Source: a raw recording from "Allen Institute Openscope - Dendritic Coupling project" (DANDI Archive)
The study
Mice were habituated to Gabor-patch sequences and natural movies, whose patterns were violated in later sessions. The collection was made to ask whether coupling between apical dendrites and cell bodies of pyramidal neurons depends on how well visual input matches predictions.

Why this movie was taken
It is one recording of many, not chosen for what it shows, and may be uneventful. Awake, head-fixed female mouse (Rbp4-Cre;Camk2a-tTA;Ai93, 112 days), lateromedial visual area, free to run on a wheel; recorded running speed is 0 cm/s throughout. Layer 5 pyramidal neurons express GCaMP6f (brighter when calcium rises). Two planes were imaged simultaneously by two-photon at 9.5 Hz: left, nominal 10 µm, aimed at apical dendrites; right, nominal 330 µm, aimed at cell bodies. Bright cells can ghost at the same spot in the other panel. Movies: 'worms' reversed then forward 0.8-9.8 s; 'Touch of Evil' forward 10.8-19.8 s; 'flower' reversed 20.8-29.8 s; 'Touch of Evil' reversed then forward 30.8-39.8 s, and reversed 40.8-49.8 s; 1 s blanks between. Clip 0-50.11 s, 160 frames, each averaging 3 raw frames (about 0.3 s). Motion-corrected and denoised by the authors; contrast fixed but separate per panel, gamma 0.7; scale not recorded.

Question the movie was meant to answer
Which structures in each plane change brightness, when, and is there any relation between the planes or to the movies shown?

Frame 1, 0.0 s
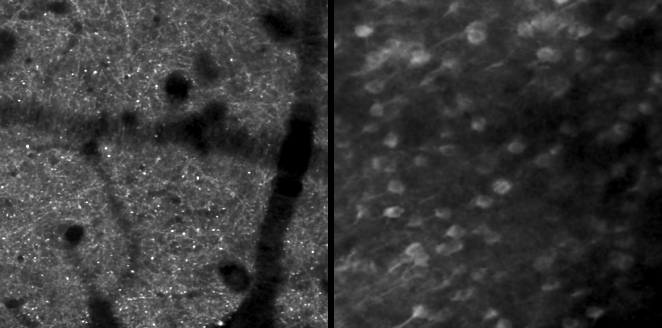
Layer 5 pyramidal neurons in this higher visual area link deep cortex to the surface: each soma sends an apical dendrite upward to branch into a tuft in layer 1. In other work, basal and perisomatic dendrites receive much of the feedforward drive, whereas tufts receive substantial feedback. Sodium spikes can back-propagate into the tuft, and dendritic calcium spikes can promote somatic bursts. Calcium entering through voltage-gated channels and NMDA receptors brightens GCaMP6f, so the experiment asks whether familiar and altered movies change how the two compartments couple.

The mouse is stationary and the first movie has not begun. In the superficial plane, fine dendritic branches form a dense mesh studded with bright points, probably spines or processes crossing the plane, interrupted by vessels whose blood carries no indicator. In the deeper plane, many somata show brighter cytoplasm around a dimmer nucleus, as expected for largely nucleus-excluded GCaMP, and some extend tapering oblique processes, probably proximal dendrites. A few somata are brighter than their neighbours, but one frame cannot separate activity from higher expression; the dim side lies partly beneath the large vessel and may be shadowed rather than silent. No dendrite can yet be matched to its soma.

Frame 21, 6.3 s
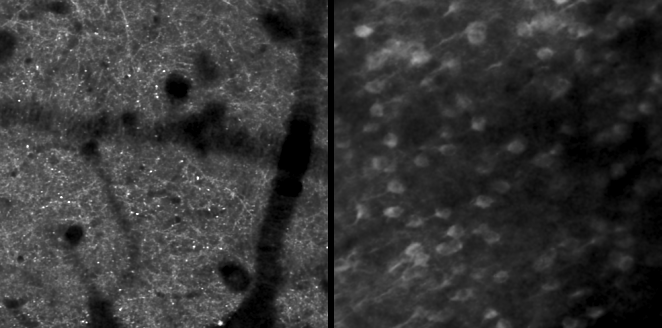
Individual layer 5 neurons fire briefly and at different times during the "worms" movie, which starts reversed, rather than as a population. One soma flares strongly, filling its proximal dendrites with calcium signal: it is already well up at 0.6 s, peaks at 0.9 s and has largely recovered by 2.2 s, which fits a burst of spikes followed by calcium clearance. Its rise straddles or precedes movie onset at 0.8 s, so visual drive is doubtful. Other somata brighten more weakly at 2.2 and 4.1 s. A soma bright at 0.0 s soon dimmed, so at least that early difference was activity rather than expression.

Several separated branches in the superficial plane start to light up together at 5.0 s, peak at 5.4 s and are back near baseline by 6.3 s. They probably belong to one tuft, invaded by back-propagating spikes or a dendritic calcium spike; simultaneous input to several cells is an alternative. No soma flares strongly with them, but one cut by the plane's edge brightens moderately and fades over the same frames, a possible partner or a chance match. The 0.9 s soma has no obvious tuft partner; its branches may lie outside the imaged plane.

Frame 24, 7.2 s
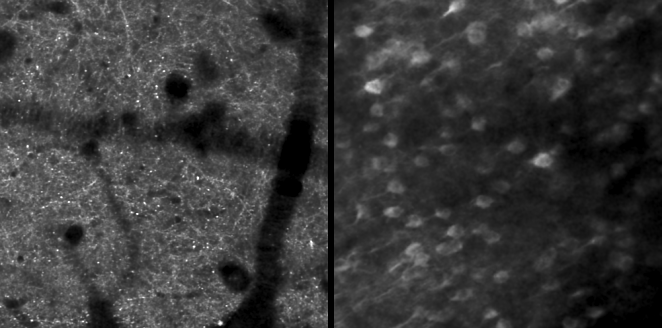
Several layer 5 neurons now fire within about half a second, the densest cluster of somatic activity so far. One soma jumps in brightness at 6.9 s and stays high at 7.2 s, when a second soma beside the shadowed zone and a third with a short process at the plane's edge also flare; a fourth brightens more weakly. Each climbs within one or two frames, as expected of short spike bursts opening voltage-gated calcium channels. Most neighbours hold steady, so this is a sparse group rather than a whole-plane brightness shift. Shared visual or feedback input could recruit these cells nearly together, but so could chance.

In the superficial plane, one short dendritic segment beyond the large vessel brightens at 7.2 s. Its position matches none of the flaring somata, arguing against ghosting, but its parent cell is unknown.

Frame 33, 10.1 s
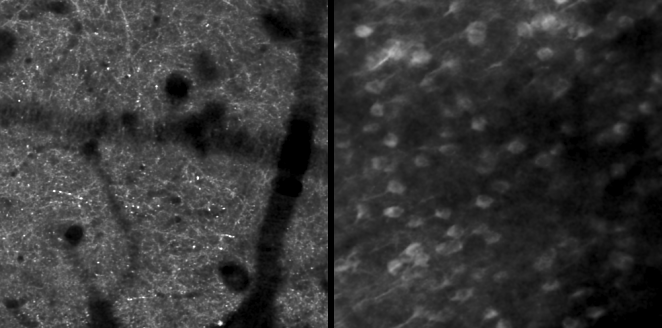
The layer 5 cluster peaks together and then dissolves into single-cell events, some paired with superficial branches. At 7.6 s the soma beside the shadowed zone, the edge soma and a third soma with a dim nucleus are all brightest, while the soma that led at 6.9 s is already fading. Branches at one edge of the superficial plane also brighten at 7.6 s and fade by 8.2 s, just as another soma, within a crowded group, rises to a moderate level. A soma inside the shadowed zone peaks at 9.1 s, so at least some cells there are dimmed, not silent. At 9.5 s the crowded-group soma flares again and one of the same edge branches brightens weakly; the repeat makes this pair a candidate for one neuron.

Scattered superficial segments begin to brighten at 9.8 s, as the movie ends, and are stronger by 10.1 s, probably one tuft. A thin oblique process among the somata flashes at 10.1 s. Positions exclude simple ghosting, but a shared offset response or chance could explain this overlap as well as coupling.

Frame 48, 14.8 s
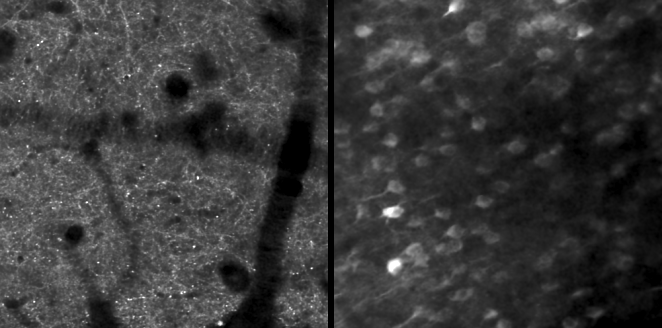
One layer 5 neuron climbs slowly from about 9.8 s, is clearly rising by 10.4 s and fires strongly from 10.7 s, staying bright through 14.8 s. GCaMP6f typically decays well within a second or so after a short burst, so this cell is probably spiking repeatedly; its dip at 13.2 s and rebound at 13.9 s support renewed calcium entry. Its rise starts in the blank, so "Touch of Evil" did not start this firing, though it could have strengthened it.

Other neurons join sparsely: a star-shaped soma nearby brightens at 11.7-12.6 s, the edge soma flares at 12.6-13.2 s, fades, then returns at 14.8 s, and another soma flares at 14.8 s.

The superficial segments lit from 9.8 s are also unusually persistent: they hold through 10.7 s, decline to about a third by 12.6 s, brighten again at 12.9-13.2 s and are back to baseline by about 15 s. Their long activity overlaps that of the persistent soma, but they lead its strong rise and rebrighten while it dips, so the match is loose. Shared input, or a partner outside the plane, remains as likely.

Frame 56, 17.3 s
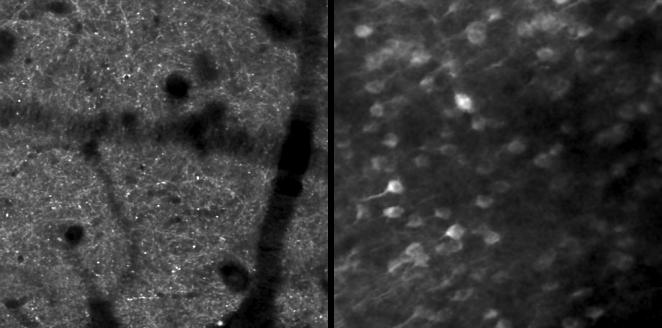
Layer 5 activity passes from one set of neurons to another during forward "Touch of Evil". The two somata brightest at 14.8 s decline: one fades from 15.1 s, while the other brightens further at 15.1 s before dimming, consistent with one last burst and then calcium removal.

At 15.1 s the superficial edge branches seen at 7.6 s light up again, more strongly, and the soma in the crowded group surges with them, as it did then. The branches are dark by 15.8 s while the soma fades more slowly. This cell has brightened with these branches at 7.6, 9.5 and 15.1 s, from a distant position that excludes simple ghosting. One neuron with a tilted or wide-spreading apical dendrite would explain it; a shared input to two cells is not ruled out.

A soma with a long, tapering process brightens clearly by 16.1 s and stays high through 17.0 s, easing by 17.3 s. Its process brightens with it, so calcium rises in this proximal dendrite as well as the cell body, probably through repeated spikes. Another soma starts at 17.0 s and flares at 17.3 s, as a third joins. No matching tuft signal accompanies these later somatic events.

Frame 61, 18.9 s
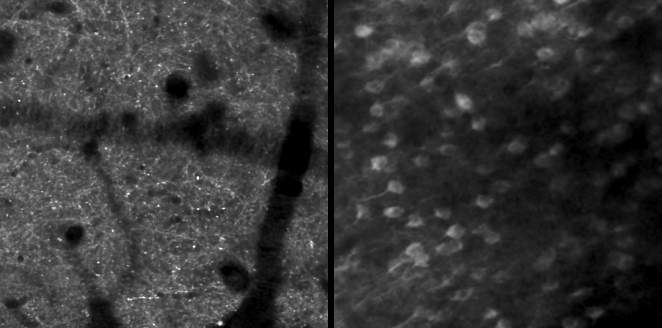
A branched superficial dendrite now produces one of the clearest dendritic events so far, while layer 5 somata keep handing activity from cell to cell. Calcium rises faintly along the dendrite at 17.6 s, fills a long stretch on both sides of a branch point at 18.0 s, and is mostly gone by 18.3 s. Such an extended signal suggests an actively spreading or back-propagated spike rather than input to single spines. Its quick fall fits a brief event in a thin process, whose large surface relative to volume helps clear calcium.

In the deeper plane, two somata peak together at 17.6 s. One dims within a frame or two, while the other fades gradually through 18.9 s. A third switches on at 18.0 s, in the same frame as the dendrite's peak, and is brightest at 18.3 s; two more rise modestly at 18.6 s. The third cell is therefore the closest match in time. Position argues against ghosting, but ongoing somatic activity makes chance overlap likely, and ownership remains unknown.

At 18.9 s the short segment beyond the large vessel that lit at 7.2 s brightens again, without a clear somatic partner.

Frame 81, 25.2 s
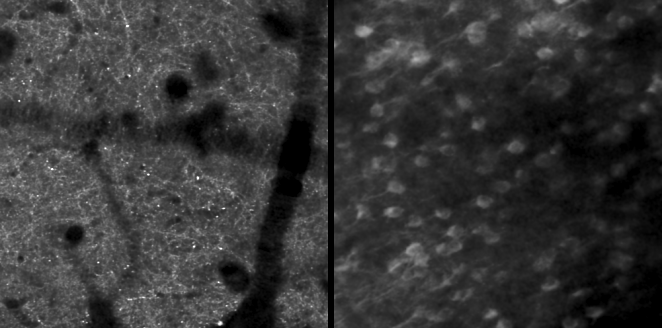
Layer 5 activity thins out as "Touch of Evil" ends, then resumes as a loose succession of cells during reversed "flower". Most somata still bright at 18.9 s lose calcium through the blank. From "flower" onset, one soma at the edge of a tight cluster rises, peaks at 21.7 s and is close to baseline by 23.0 s, probably after a second of renewed spiking. The timing permits an onset response, but a single event cannot establish one.

At 21.7-22.1 s, a long, thin superficial dendrite also lights up, brightest at 22.1 s and largely gone by 22.7 s, probably a regenerative or back-propagated event. Three somata are candidates at positions that exclude simple ghosting: the cluster soma and a weaker, reactivated one peak just before it at 21.7 s, while another rises with it at 22.1 s, is brightest at 22.4 s and stays elevated to about 24.6 s. Ownership is therefore unknown.

Different somata flare in turn at 23.3 s and, around a dim nucleus, at 24.3 s. The latter has largely recovered by 25.2 s, and neither has an obvious dendritic partner.

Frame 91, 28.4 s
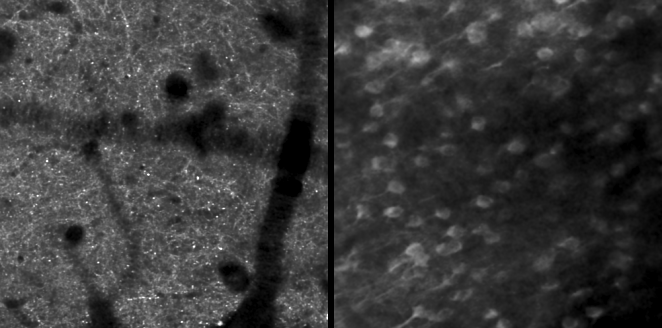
Layer 5 neurons keep firing sparsely during reversed "flower", mixing brief events with one slow rise. A small soma near the middle of the plane brightens by 25.8 s, stays bright at 26.2 s and is close to baseline by 27.1 s, consistent with a short spike burst. A neighbour is brightest at 25.5 s and rises again at 26.8 s, then fades, perhaps after two bursts. The cluster soma that fired early in "flower" also rises modestly at 26.5-26.8 s.

A different cell, a soma near the plane's edge with an oblique process, is at baseline until 26.2 s and then climbs gradually, though only modestly, through 28.4 s, mainly in its soma. A steady rise over two seconds is slower than a single GCaMP6f transient, so low-rate spiking may be adding calcium; a small focus change could contribute. At 28.4 s, another soma at the plane's edge brightens clearly.

No distinct branch lights up in the superficial plane; its slightly crisper mesh at 28.4 s is plane-wide and accompanied by a small brightening of the deeper plane, so a focus change or diffuse background activity is likelier than one tuft. Somatic firing here therefore has no visible tuft counterpart, though partner branches may lie outside the plane.

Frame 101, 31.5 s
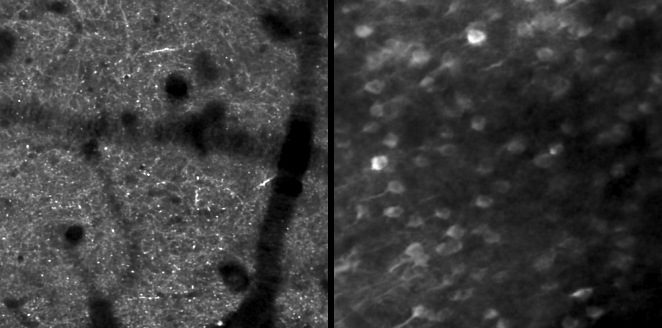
Layer 5 neurons produce one of the most widespread tuft events so far before "flower" ends, together with a long, strong somatic burst. Scattered superficial branches start to brighten at 28.7 s and peak at 29.0 s, as calcium surges in the edge soma with the oblique process that was slowly rising at 28.4 s. The branches have mostly faded by 29.3 s. The thicker process stays bright to 29.6 s, and the soma remains intensely bright through the start of the blank, until 30.3 s, so this cell probably keeps spiking after the branches have dimmed. Thin processes in the deeper plane rise and fall with the branches almost frame for frame, without an obvious soma; they are the closest match, so a cell body outside that plane may own some of the tuft signal.

Another soma flares only around 29.3 s. No new burst follows "flower" offset. A different soma fires strongly by 30.9 s, too close to "Touch of Evil" onset to separate from a preceding small rise. It remains bright at 31.5 s as another soma flares, two more brighten and several separated tuft segments light up. Repeated coincidence is suggestive, but shared input, stimulus timing or chance could still explain it.

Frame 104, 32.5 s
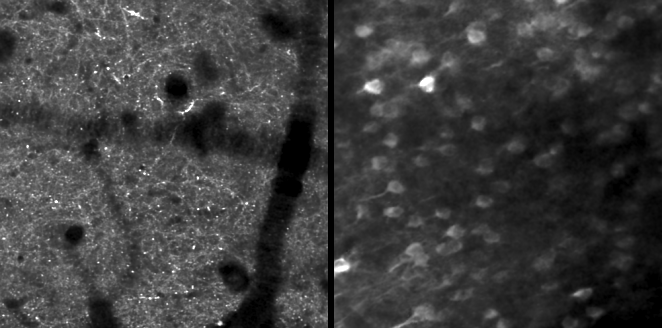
Layer 5 activity passes to a new set of neurons, and a different set of tuft branches gains calcium alongside them. The branches lit at 31.5 s dim by 31.8 s and are largely back to baseline by 32.1 s. The smaller of the two bright somata also recovers by then, while the one firing since 30.9 s declines more slowly, either from a larger calcium load or a few further spikes.

One soma starts rising at 31.8 s. By 32.1 s two more have joined, one at the plane's edge, and all three are brighter still at 32.5 s, as expected if spikes keep adding calcium faster than it is cleared. Several separated superficial branches, some beside a vessel, appear at 32.1 s and also intensify at 32.5 s. This parallel build-up, at positions that argue against ghosting, fits a tuft invaded by repeated somatic spikes or helping to drive them. With three candidate somata, ownership and direction remain unknown, and shared input is possible.

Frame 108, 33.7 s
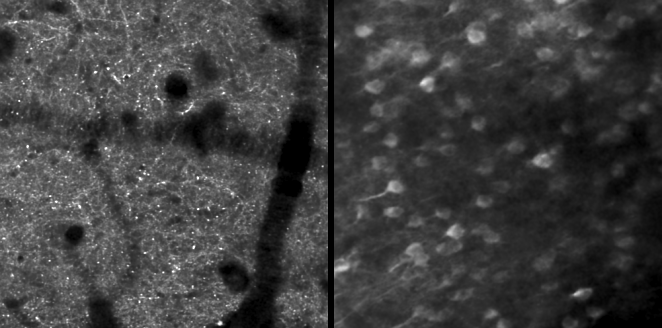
Tuft activity moves through three sets of branches in about a second, faster than the somatic signals turn over. The branches lit at 32.5 s are mostly dim by 32.8 s, while the three bright somata fade more gradually, as expected if thin dendrites clear calcium faster. Segments near the large vessel light up at 32.8 s and persist into 33.1 s, when only weak rises appear in shadowed deep cells.

At 33.1 s, calcium fills a long superficial dendrite on both sides of its branch point: it is the dendrite that lit at 18.0 s. It is still bright at 33.4 s and largely gone by 33.7 s, lasting longer than before, and its extent again favours a regenerative or back-propagated spike. A soma near the opposite corner of the deeper plane, already raised since 31.5 s, flares at 33.1 s and eases by 33.7 s, but had barely risen at 18.0 s. A small shadowed soma also peaks at 33.1 s. Either could be the owner; neither is proven.

At 33.7 s, another soma flares and the one with the tapering process rises modestly. Branches of the 32.5 s set relight, more weakly, as one of their three candidate somata edges up again.

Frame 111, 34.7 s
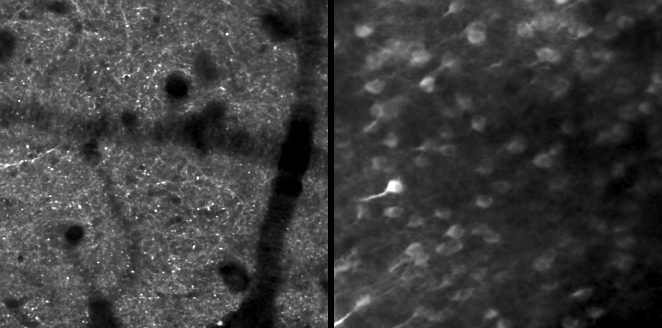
Layer 5 activity reaches its widest spread so far, with about a dozen deep structures bright at 34.0-34.4 s. The neuron with the tapering process leads it: its soma and proximal dendrite surge together at 34.0 s and remain very bright at 34.7 s, so it is probably firing a sustained burst that also invades the dendrite. The soma that flared at 33.7 s stays high at 34.0 s, then recovers by 34.7 s. A short superficial branch beside a vessel fades over a similar period.

At 34.4 s, a long dendrite at the edge of the superficial plane fills with calcium and stays bright at 34.7 s. It appears about one frame after the tapering cell's surge, at a position that argues against ghosting. That lag could suit back-propagation, but the same soma fired strongly at 17.0 s without lighting this dendrite, which weakens the pairing. A corner process, which switches on at 34.4 s and brightens at 34.7 s together with an adjacent soma, follows the dendrite's time course more closely. Shared input remains possible.

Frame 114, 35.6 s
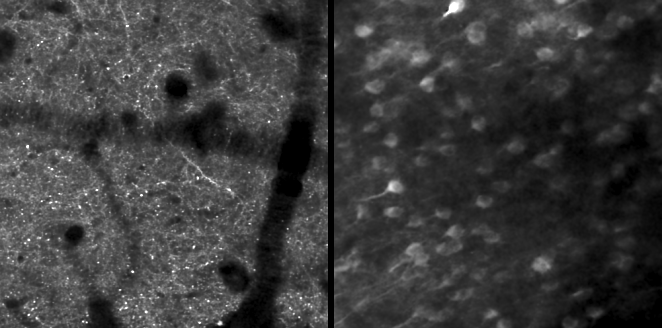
Layer 5 activity moves to another tuft branch and at least two newly active somata during this "Touch of Evil" segment. The edge dendrite bright at 34.7 s is mostly dark by 35.0 s, while the soma with the tapering process fades only gradually through 35.6 s. That fits slower calcium clearance from the soma or a few extra spikes, and leaves their pairing unproven.

A different superficial dendrite appears at 35.0 s, brightens strongly along a long stretch by 35.3 s and is fading at 35.6 s, probably from a regenerative or back-propagated spike. A rounded soma rises over the same frames, as does the soma with a short process at the plane's edge, which remains very bright at 35.6 s. Their positions argue against ghosting of this dendrite, but ownership is unknown and shared input is possible.

A short superficial segment flashes at 35.0-35.3 s almost directly over the rounded soma. Its thin, elongated shape, and the near absence of ghosts above brighter somata, mark it as a dendrite. It could be an apical branch of that cell, rising steeply toward the surface, but one event cannot show this.

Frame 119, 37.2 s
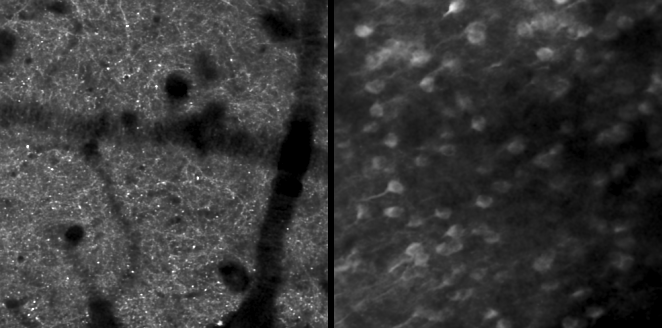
Layer 5 activity thins to a few brief somatic events, and the tuft signal switches off first. The superficial dendrite still bright at 35.6 s is almost gone by 35.9 s, when the rounded soma has also lost most of its signal. The soma with the tapering process eases toward baseline by about 36.6 s. The soma at the plane's edge declines slowest and is still bright at 37.2 s, probably from a larger calcium load or some further spikes.

A thin process beside the dense soma cluster flashes at 36.2 s, as a separate soma starts to brighten. At 36.6 s that soma peaks, while an elongated cell in the cluster and a small soma in the shadowed zone flare; all are weaker by 37.2 s, as after short bursts. The flashed process may belong to the cluster cell, but this is a guess.

No distinct superficial branch accompanies these events, so somatic firing here again lacks a visible tuft partner, which may simply lie outside the plane.

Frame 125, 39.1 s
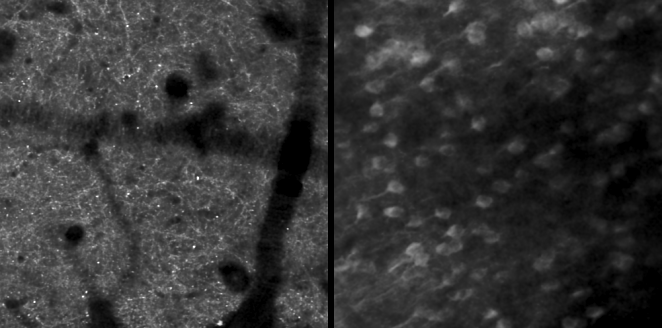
Layer 5 activity falls to a few small events and then to near quiet before this "Touch of Evil" segment ends. The soma at the plane's edge, slow to recover in the previous interval, drops to about half its peak by 37.5 s, holds there until 38.4 s and then declines again, so a few further spikes may delay its calcium removal.

A small soma in the shadowed zone brightens at 37.5 s, is still bright at 37.8 s and fades by 38.4 s. A short superficial segment just beyond the broad vessel follows a similar course, strongest at 37.8 s and gone by 38.1 s. Their positions argue against ghosting, but the short lit length could reflect a local dendritic event as easily as a spike-invaded tuft branch, so ownership stays unknown. An elongated structure at another edge of the deeper plane, probably a soma with adjoining processes, also flares at 37.8-38.1 s, offering a second possible partner or mere chance overlap.

By 38.8-39.1 s neither plane shows a distinct new event, although the movie is still playing; visual stimulation alone does not keep these cells visibly active.

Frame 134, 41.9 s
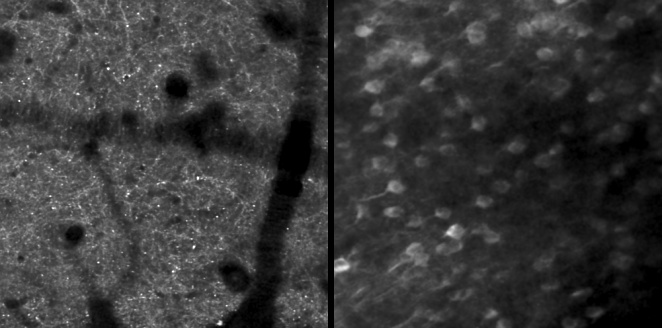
Layer 5 activity restarts with small somatic events across the blank, then strengthens after reversed "Touch of Evil" begins. A small soma flares at 39.7 s, just before the blank, and is fading by 40.3 s. A second small soma brightens by 40.0 s, stays elevated at 40.3 s and fades by 41.6 s. Both fit short bursts, and the timing of the first argues against a response to movie offset.

At 41.6 s, calcium lights aligned superficial segments extending to both sides of the large vessel, probably one long dendrite carrying a regenerative or back-propagated spike; most of it dims by 41.9 s. A soma in the shadowed zone flares at 41.6 s and also eases by 41.9 s, making it the closest match in time, at a position that argues against ghosting. However, a soma at the plane's edge is also rising then and becomes very bright at 41.9 s, when another soma flares and a third brightens modestly. Ownership thus stays unknown, and shared visual or feedback input or chance could explain the overlap.

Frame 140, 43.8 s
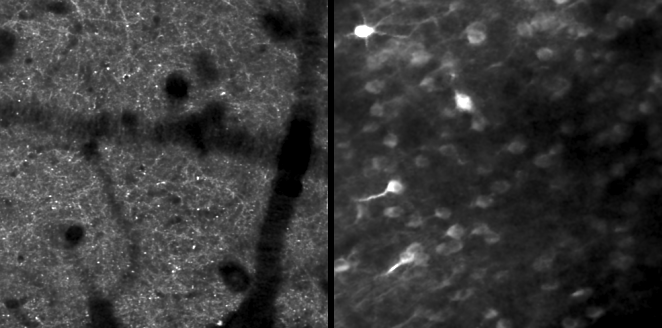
Layer 5 activity builds to a strong, nearly synchronous burst, but the clearest tuft event comes before it. Two somata brighten at 42.2 s and fade, while the edge soma that rose at 41.9 s stays bright to 43.2 s. Short superficial segments light up at 42.5 s. The branched dendrite that fired at 18.0 and 33.1 s then fills with calcium a third time at 42.9 s, stays bright at 43.2 s and is mostly dim by 43.5 s, probably after a regenerative or back-propagated spike.

Two neighbouring somata brighten at 42.9 s. The corner soma that flared with this dendrite at 33.1 s rises at 42.9 s and peaks at 43.2 s, and the small shadowed soma active then also brightens at 42.9 s. Joining two of the dendrite's three events makes both likelier partners, though the corner soma also fired at 31.5 s without it.

Two further somata start rising at 43.5 s. At 43.8 s they become intensely bright as the soma with the tapering process and a thin process beside the dense cluster surge with them. Calcium also fills several proximal dendrites of one soma, implying vigorous spiking. No extended tuft branch joins this burst. The earlier dendrite leads it by nearly a second, too long for simple direct triggering; shared drive or chance could align these cells.

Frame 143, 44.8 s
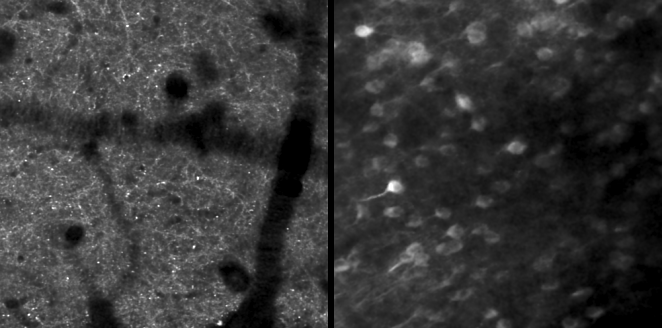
The synchronous layer 5 burst winds down as calcium removal overtakes entry, and the thin processes dim before the cell bodies. The soma that filled several proximal dendrites stays intensely bright at 44.1 s, but those dendrites are already fading and are almost lost by 44.4 s. The process of the tapering cell likewise weakens by 44.4 s while its soma remains bright. Seen within single neurons, this supports the earlier idea that a large surface-to-volume ratio speeds dendritic clearance, although display saturation may hide some of the somatic decline. The process beside the dense cluster also drops sharply by 44.4 s, and the other intense soma fades steadily.

New cells take over: a soma within a crowded group rises from 44.4 s and is brighter at 44.8 s, when another near the shadowed zone flares abruptly, probably with short bursts. No distinct extended tuft branch joins either the decay or these onsets, so even vigorous somatic firing has no visible superficial partner here; the relevant tufts may lie outside the plane.

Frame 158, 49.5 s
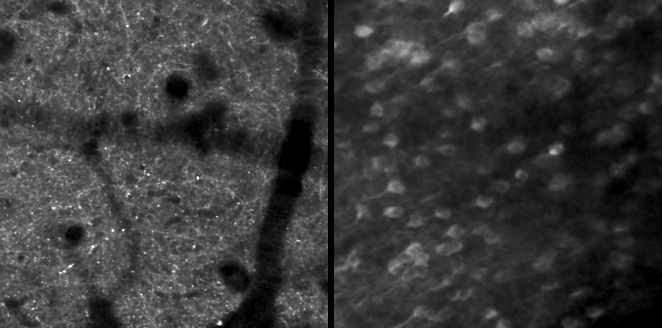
Layer 5 activity settles back into sparse firing as the earlier burst clears, then tuft branches gain calcium again just before this "Touch of Evil" segment ends. The soma with the tapering process drops sharply by 45.4 s and is near baseline by 46.3 s; the two somata that rose at 44.4-44.8 s also recover.

A small soma barely detectable at 44.8 s becomes bright by 45.4 s and stays elevated through 48.5 s. Its dip at 47.9 s and rebound at 48.5 s suggest renewed spiking rather than one slowly decaying transient; it is dimmer by 49.5 s. By contrast, a soma in the shadowed zone starts to rise at 46.0 s, is intensely bright at 46.3 s and has mostly faded by 47.3 s, fitting a short burst.

The soma with a short process at the plane's edge brightens by 48.5 s, peaks at 48.9 s and is still raised at 49.5 s. At 49.5 s another soma flares, and several short, separated superficial segments light up within the same frame, probably tuft branches, at positions that argue against ghosting. The shared onset permits coupling, but the order within a third of a second is unresolved and ownership is unknown.

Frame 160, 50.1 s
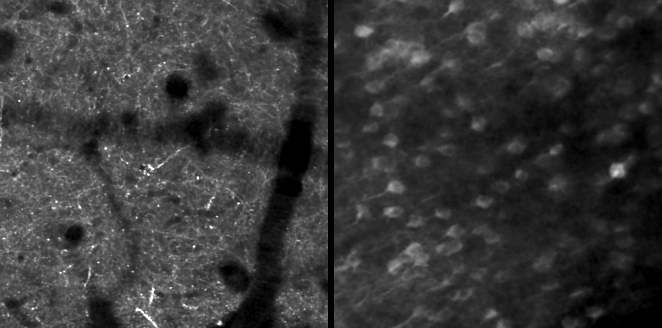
Layer 5 neurons end the clip with one of the most widespread tuft events seen and a single strong somatic burst. A soma in the shadowed zone is barely brighter at 49.8 s and flares at 50.1 s, probably as a few spikes become a vigorous burst. A neighbour brightens modestly at 49.8 s and eases, while the soma that flared at 49.5 s fades by 50.1 s.

At 50.1 s, calcium also fills several widely separated superficial segments, hardly visible at 49.8 s. They probably belong to one or more tufts with regenerative or back-propagated spikes, at positions that exclude simple ghosting from the bright soma. Soma and branches rise together, from about a tenth of their final brightness one frame earlier, so neither visibly leads and direction cannot be read. A different short branch, lit from 49.5 s, was brightest at 49.8 s and is already fading.

The surge falls just after the movie ends, as another tuft event did near 10 s. An offset response is possible, but no new burst followed the offset near 30 s, which argues against a consistent one. Across the clip, repeated overlap between planes remains suggestive; it does not demonstrate coupling.

